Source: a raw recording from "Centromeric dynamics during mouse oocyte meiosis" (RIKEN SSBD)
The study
A collection of confocal time-lapses on SUMO, PIAS ligases, Sgo2 and PP2A at centromeres, and on centromeric cohesion, in mouse oocytes. Other movies in the set use CENP-C fused to the SUMO ligase PIAS1, or to its dominant-negative C350S form.

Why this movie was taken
It is one recording of many and was not chosen for what it shows. This oocyte expresses mNeonGreen-CENP-C without PIAS1, so it is probably a control for the PIAS1 fusions, though the record does not say so. Green is mNeonGreen-CENP-C, a centromere protein; magenta is H2B-mCherry (chromosomes). There is one fluorescence panel, a maximum projection of 10 planes 2.7 µm apart, so depth is lost and objects at different heights can overlap. Field 30 µm, 0.068 µm per pixel. The 42 frames are about 20.1 min apart, from 0 to 822.3 min, but 25 are missing and black, so events can fall in gaps. The meiotic stage at the first frame is not recorded, and no treatment time is given. Jumps of the whole field are probably the microscope re-centring. Images are smoothed, gamma 0.8, with one fixed contrast per channel; bleaching is uncorrected.

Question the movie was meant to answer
How do the chromosomes and the CENP-C signal behave over time in an oocyte expressing the fusion without PIAS1?

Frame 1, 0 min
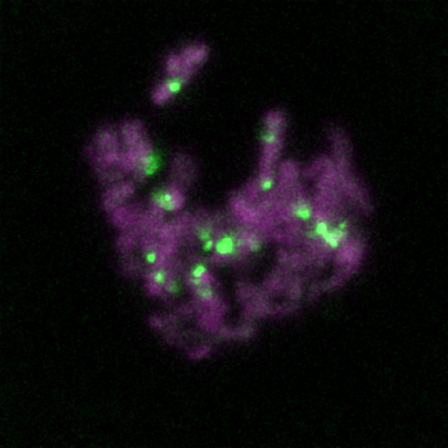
This is a mouse oocyte in meiosis, followed through its chromosomes (H2B-mCherry) and a centromere protein, mNeonGreen-CENP-C. In meiosis I, mouse oocytes have 20 bivalents, each a pair of homologous chromosomes held together by crossovers and arm cohesion. CENP-C sits on centromeric chromatin and helps build the kinetochore that grips spindle microtubules. The two sister kinetochores of each homolog normally act together, so the homologs are pulled to opposite poles at anaphase I while protected centromeric cohesion keeps sisters joined until meiosis II. Because this oocyte lacks the PIAS1 fusion, it probably shows how chromosomes behave when CENP-C is tagged but no extra SUMO ligase is brought to centromeres.

The chromosomes are already condensed but not aligned, which best fits prometaphase I, probably early, after nuclear envelope breakdown; neither envelope nor spindle is labelled. They form an irregular, hollow-looking mass with arms protruding and one chromosome body lying apart. CENP-C is concentrated in discrete foci, so the fusion is reaching centromeres. One protruding arm carries two foci about 3 µm apart, possibly the homologous centromeres of a single bivalent. The largest foci are probably several clustered centromeres, although overlap in the projection could also merge them.

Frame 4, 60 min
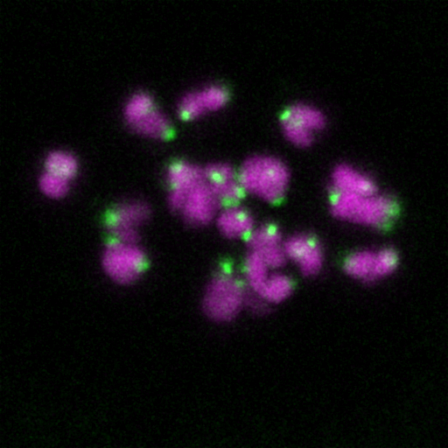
Over this hour the oocyte's chromosomes have compacted and come apart into individual bivalents. The tangled mass is now a set of short, thick bodies with brighter H2B, as expected when condensin shortens the chromosomes, although newly made H2B-mCherry may add to the brightness. Fewer than 20 can be counted, probably because some still overlap.

The large CENP-C clusters have largely given way to smaller foci, so grouped centromeres have probably dispersed with their chromosomes. Many foci sit at the tips of the bodies, as expected for mouse telocentric chromosomes. Several bodies carry foci at both ends, about 3 µm apart in one case, which fits homologous centromeres facing away from each other while the homologs stay joined.

No metaphase plate has formed: some bivalents crowd centrally while others lie well out to the sides, in varied orientations. This is prometaphase I, with spindle attachments probably still being made. The looser chromatin at 0 min therefore fits a start very close to nuclear envelope breakdown, probably just after it. In two other oocytes of this set, whose nucleolus can be seen in transmitted light, similar threads are seen once the nucleolus has vanished and separate into bivalents within about half an hour.

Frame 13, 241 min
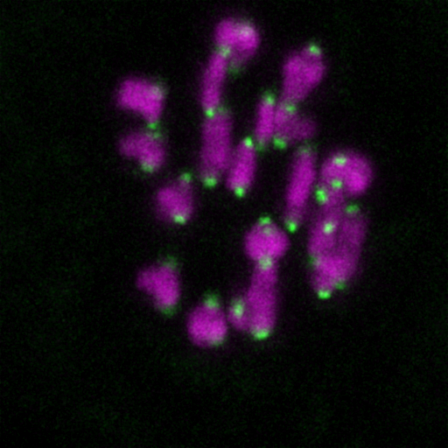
The oocyte's bivalents have largely become bi-oriented: the homologous centromeres of most now appear to be pulled toward opposite spindle poles, while crossovers and arm cohesion hold the homologs together. The varied orientations at 60 min have given way to one shared direction, which probably marks the axis of the unlabelled spindle. Many bivalents carry CENP-C at both ends along it. Clear pairs of foci sit about 3 to 5 µm apart, and several bivalents are drawn into straight rods, as expected when kinetochore microtubules pull against the chiasmata.

Alignment lags behind orientation. Bivalents remain staggered along the axis over nearly 20 µm, some almost end to end, instead of forming a compact plate. This is probably late prometaphase I with incomplete congression, although projecting a tilted plate could exaggerate the spread. A few overlapping bivalents at one side cannot be paired confidently. No separated sets of homologs are visible, so anaphase I has apparently not begun.

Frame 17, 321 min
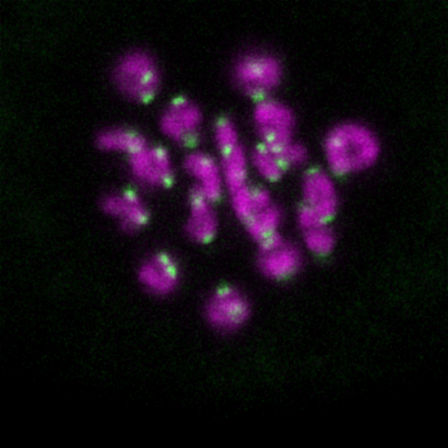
The oocyte is still holding its homologs together in meiosis I. Most traceable bivalents keep CENP-C at two separate sites, and no separated sets of homologs have formed. Their shared axis has swung round by about 30° together, a turn already complete at 281 min, so the spindle itself has probably turned.

It then seems to have tipped toward the line of sight. Projected centromere pairs, mostly 2–4 µm apart at 281 min, are now 1–3 µm, while one outer bivalent shows an open ring, probably joined by crossovers on both sides of its centromeres. Weaker tension could also shorten the spacing, but a coordinated tilt seems likelier. If so, the persistent spread of nearly 20 µm may now be partly a plate seen obliquely. At 241 min the pairs were longer, so the stagger seen then was probably real.

The chromosomes now lie about 15 µm from the oocyte's edge in projection, down from 17–18 µm at 281 min, so the spindle may have begun to migrate toward the cortex.

A few CENP-C foci look like tight doublets. The clearest, 1 µm apart along the spindle axis, holds the only foci on its bivalent, so it is probably a foreshortened pair of homologous centromeres; narrower ones lying across the axis may be sisters.

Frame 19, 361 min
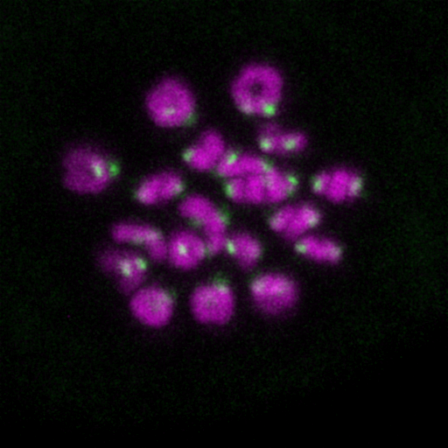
The oocyte is still in meiosis I with its homologs joined. About 19 bodies can now be told apart, close to the expected 20 bivalents, and the clearest carry CENP-C at opposite ends, mostly about 2 to 2.5 µm apart. Anaphase I has not begun.

The whole set has turned again. Most resolvable centromere pairs now share an axis roughly 70–75° from the one at 321 min, so the spindle has probably reoriented as a unit; bivalents re-attaching one by one would be less likely to end up sharing a direction. The path between is unseen.

The bivalents now form a broad, rounded array about 20 by 17 µm, and several at its edge look like discs or a ring with foci near each other. This fits a plate seen obliquely or partly end-on, where a modest tilt could swing the projected axis widely. The spread therefore says little about congression at this moment.

The centre of the chromosomes now lies about 14 µm from the nearest oocyte edge in projection, about a micrometre closer than at 321 min, so movement toward the cortex has probably continued.

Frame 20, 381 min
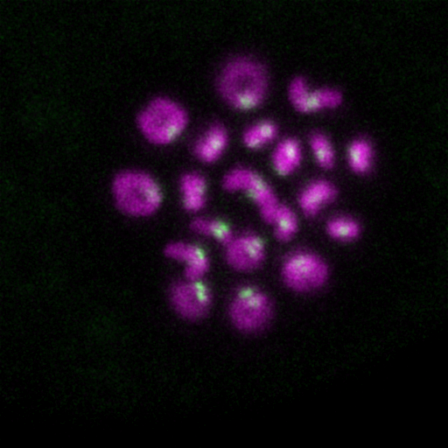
The oocyte is still holding its homologs together, and its metaphase I spindle now probably points almost along the line of sight. Centromere pairs that lay about 2–2.5 µm apart mostly appear within 1.5 µm of each other or overlap, on nearly every body at once. A shared tilt explains this better than loss of tension, which should not rearrange the whole array.

About 20 bodies can now be separated, matching the 20 bivalents. Ring, disc and bent forms persist, and many still show two CENP-C sites, arguing against anaphase I.

The bivalents form a rounded array about 18 µm across, probably the plate seen near a pole. Around its rim, large rings and discs carry CENP-C on their inward side, so centromeres sit toward the spindle while arms splay outward, probably excluded by its dense microtubules. The spread since 321 min is therefore probably mostly plate width, though alignment in depth remains unseen.

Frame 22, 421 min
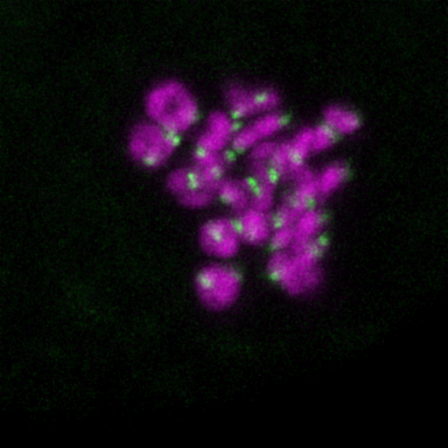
The oocyte's metaphase I spindle has probably tipped back toward the image plane, carrying its still-joined bivalents with it. At 381 min most centromere pairs nearly overlapped. Now many bivalents appear as rods on a new shared axis, with CENP-C at both ends, about 2.5 to 3.7 µm apart. Such a coordinated return fits a turning spindle better than tension that was lost and restored. Some foci project just beyond the H2B bodies, as expected if kinetochores are being pulled outward against the chiasmata. No separated homolog sets are visible, so anaphase I has not begun.

The plate is not yet compact: the array measures about 16 µm along the shared axis, including the rods' own length. Rings and discs remaining on one flank suggest that the view is still oblique, so how much of this is tilt and how much incomplete congression stays open.

Several CENP-C foci resolve into doublets under 1 µm apart. The two clearest, about 0.65 µm wide, lie across the spindle axis, as expected for sister centromeres facing the same pole and held together, though projection could pair unrelated foci.

The chromosomes lie about 13 µm from the nearest oocyte edge in projection, so the spindle is probably settling near the cortex.

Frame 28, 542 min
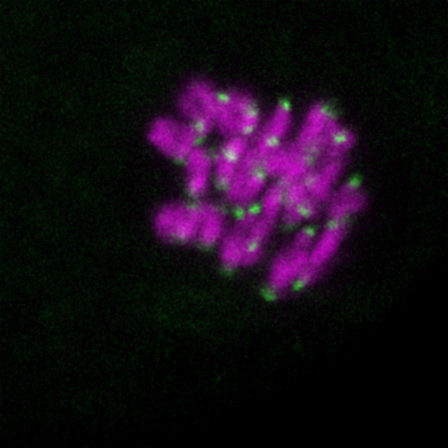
The oocyte is still in meiosis I, and its bivalents have drawn into a tighter plate while being more clearly stretched between opposite spindle poles. Several discs and rings have given way to slender rods, and the shared axis has turned by about 25°, stepwise rather than all at once. The clearest outer bivalents now carry CENP-C at opposite ends about 4.5 to 5 µm apart, up from 2.5 to 3.7 µm, although others remain near 2 to 3 µm. The spindle has probably come further into the image plane, but stronger pulling against the chiasmata could add to the lengthening.

The array has shortened from about 16 to 13.5 µm along the axis, although its rods now project longer, so congression has probably advanced. It is not perfect: some centromeres still lie level with the middle of neighbouring rods, though some tilt may remain. The chromosomes have stayed about 12 µm from the projected oocyte edge since 501 min, which fits a spindle held near the cortex.

No separate homolog sets are visible, so anaphase I has not begun. A few poorly aligned bivalents are a doubtful explanation, because the meiosis I checkpoint responds weakly to them (PMC3898714), and nothing here reports checkpoint activity.

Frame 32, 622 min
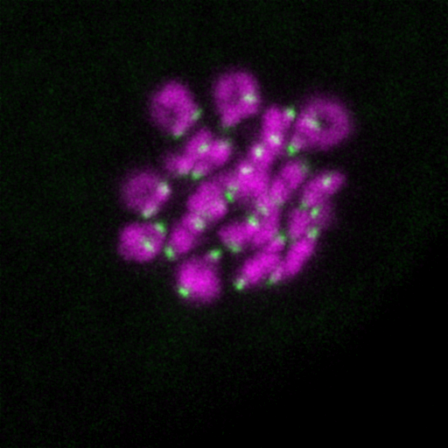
The oocyte still holds its homologs together, and its metaphase I spindle has probably tipped part-way back toward the line of sight. Rods on one flank have been replaced by open rings and discs. Their centromere pairs project only about 1.4–2.5 µm apart, while the clearest rods on the opposite flank keep CENP-C at both ends, a little over 4 µm apart. Most pairs still share one axis, close to that at 542 min, so a tilt explains this better than widespread loss of attachment.

Several rim bivalents carry CENP-C on their inward side, repeating the arms-out arrangement of 381 min. The array again measures nearly 18 µm along the axis, up from 13.5 µm. A tilted plate would produce this as its width comes into view, so it need not mean that bivalents have left the plate.

Nearly 20 bodies remain and no homolog sets have separated. In one live-imaging study, mouse oocytes entered anaphase I and made a polar body 7–9 h after envelope breakdown (PMC6168559). If the movie began near that point, this oocyte at 10.4 h is probably late, though timing varies between strains and laboratories.

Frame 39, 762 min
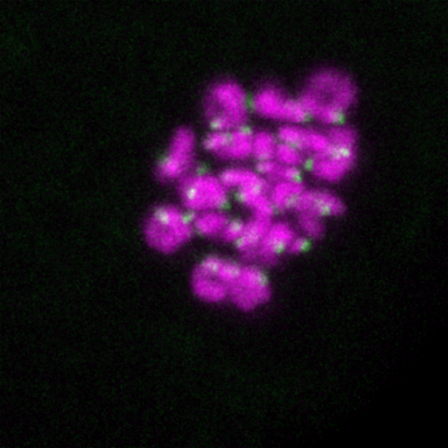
The oocyte still shows no sign of anaphase I: its homologs have not separated into two sets, and many bodies still carry CENP-C at two sites. Its metaphase I spindle has probably reoriented once more. At 702 min clear rods still lay within about 10° of the 622 min axis, but now most resolvable pairs lie about 50° from it, so the turn came in the last 60 min. Over the same hour the direction to the nearest oocyte edge shifted only slightly, the opposite way, so rotation of the whole oocyte in the image plane does not explain it; a roll out of the plane could still contribute.

These pairs project only about 1.7–2.3 µm apart among discs, rings and short rods. A spindle tilted toward the line of sight would explain this, though weaker tension cannot be excluded. A few bodies show only one clear focus, but overlap could hide its partner.

If the movie began near envelope breakdown, at nearly 12.7 h this oocyte is well past the 7–9 h reported elsewhere (PMC6168559), so a delay or arrest in meiosis I is now likelier than it seemed at 622 min. Spindle checkpoint activity, effects of the fusion, imaging stress or an unrecorded treatment could each contribute; these frames cannot distinguish them.

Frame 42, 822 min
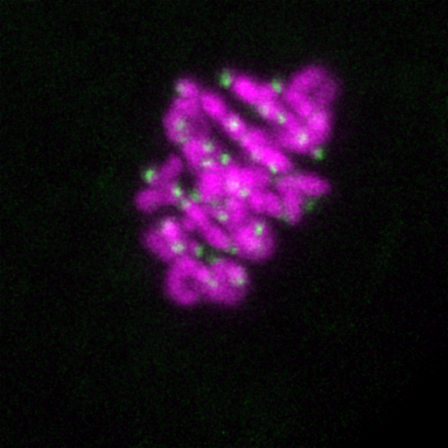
The oocyte's meiosis I spindle has probably tipped back into the image plane, and it is still stretching intact bivalents. Discs and short bodies have become slender rods on a shared axis about 25–30° from that at 762 min, with an intermediate stage at 802 min. The clearest rods now carry CENP-C at or near both ends, about 4–5 µm apart, much like the best side views at 542 min. Some foci project beyond the H2B, so kinetochores are still probably pulling against chiasmata. The weaker tension I left open at 762 min now looks unlikely as the main cause.

The array is only about 13 µm long along this axis, including the rods themselves, and nearly 17 µm wide, as flat in projection as at any time here. Most bivalents have therefore probably congressed into a plate, although two rods lie almost end to end and others are staggered by a few micrometres. Rings on the flanks show that the view remains partly oblique.

No separate homolog sets are visible at 13.7 h, the last frame, so meiosis I is probably delayed or arrested, for reasons unknown. Three other oocytes of this set with the same fusion also keep their homologs joined to the end of their movies, so this is not peculiar to one cell. CENP-C has stayed in discrete centromeric foci, so its localisation has no obvious defect.

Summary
In this mouse oocyte, meiosis I pulls homologous centromeres toward opposite spindle poles, while crossovers and arm cohesion hold each bivalent together. At 0 min the chromatin was thread-like, with several CENP-C foci in large clusters, probably just after envelope breakdown. By 60 min it had resolved into short, thick bivalents with smaller foci. By 241 min most bivalents shared an axis with CENP-C at opposite ends, so they had probably bi-oriented, but they were still scattered over about 20 µm along it.

From 321 to 822 min the homologs stayed joined while the array repeatedly changed direction. At 381 min about 20 bodies formed a rounded array with centromere pairs nearly overlapping, probably a spindle seen end-on. The clearest pairs were 4.5–5 µm apart at 542 min, foreshortened at 622 and 762 min, then reached 4–5 µm again at 822 min. A turning spindle explains this better than repeated loss and recovery of tension. In the best side views the array had shortened to about 13 µm by 542 and 822 min, so most bivalents probably congressed, though alignment stayed imperfect. From 281 to 501 min the chromosomes also came closer to the projected oocyte edge, from 17–18 to about 12 µm, consistent with spindle migration. No anaphase I was seen.

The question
The movie answers this partly. In this oocyte, mNeonGreen-CENP-C stays in discrete centromeric foci from 0 to 822 min. The chromosomes condense and individualise (0–60 min), bi-orient (by 241 min), gather into a plate (by 542 min) and remain as joined bivalents. It does not establish normal progression, because homologs never separate; any treatment is unknown, and 25 frames are missing. Three other CENP-C oocytes in the set also keep their homologs joined to 862–873 min. A same-date oocyte with the PIAS1 fusion has two chromosome sets by 521 min, and one with the dominant-negative form by 441 min. This hints at a difference between fusions, but two such oocytes, with unknown expression and treatment, cannot show that PIAS1 causes it. CENP-C amount cannot be judged because clusters disperse and bleaching is uncorrected.

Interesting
1. The homologs are still joined at 13.7 h, past the 7–9 h reported for anaphase I elsewhere (PMC6168559). Lack of separation is near certain and delay likely. Because all four CENP-C oocytes share it while two same-date fusion oocytes divided, imaging light alone is a less likely cause than the fusion, its dose or an unrecorded treatment; checkpoint activity is possible. Image securin or cyclin B1, inhibit Mps1, titrate CENP-C, and compare uninjected oocytes.

2. The bivalent array repeatedly reorients as a unit. Between 702 and 762 min its axis turned about 50° while the direction to the nearest oocyte edge barely changed, so in-plane rotation of the whole oocyte is unlikely. The spindle may be poorly anchored near the cortex, or the oocyte may roll out of the plane. Image tubulin, actin and cortical landmarks in full 3D, then perturb actin.

3. At 381 min the largest rings and discs lie on the rim, with centromeres inward; some small bodies lie there too. Dense microtubules may exclude large bivalents and push their arms outward. The arrangement is fairly clear, and partly repeated at 622 min; size sorting is a guess. Map bivalent volume against 3D distance from the spindle axis, with labelled microtubules, across many oocytes.

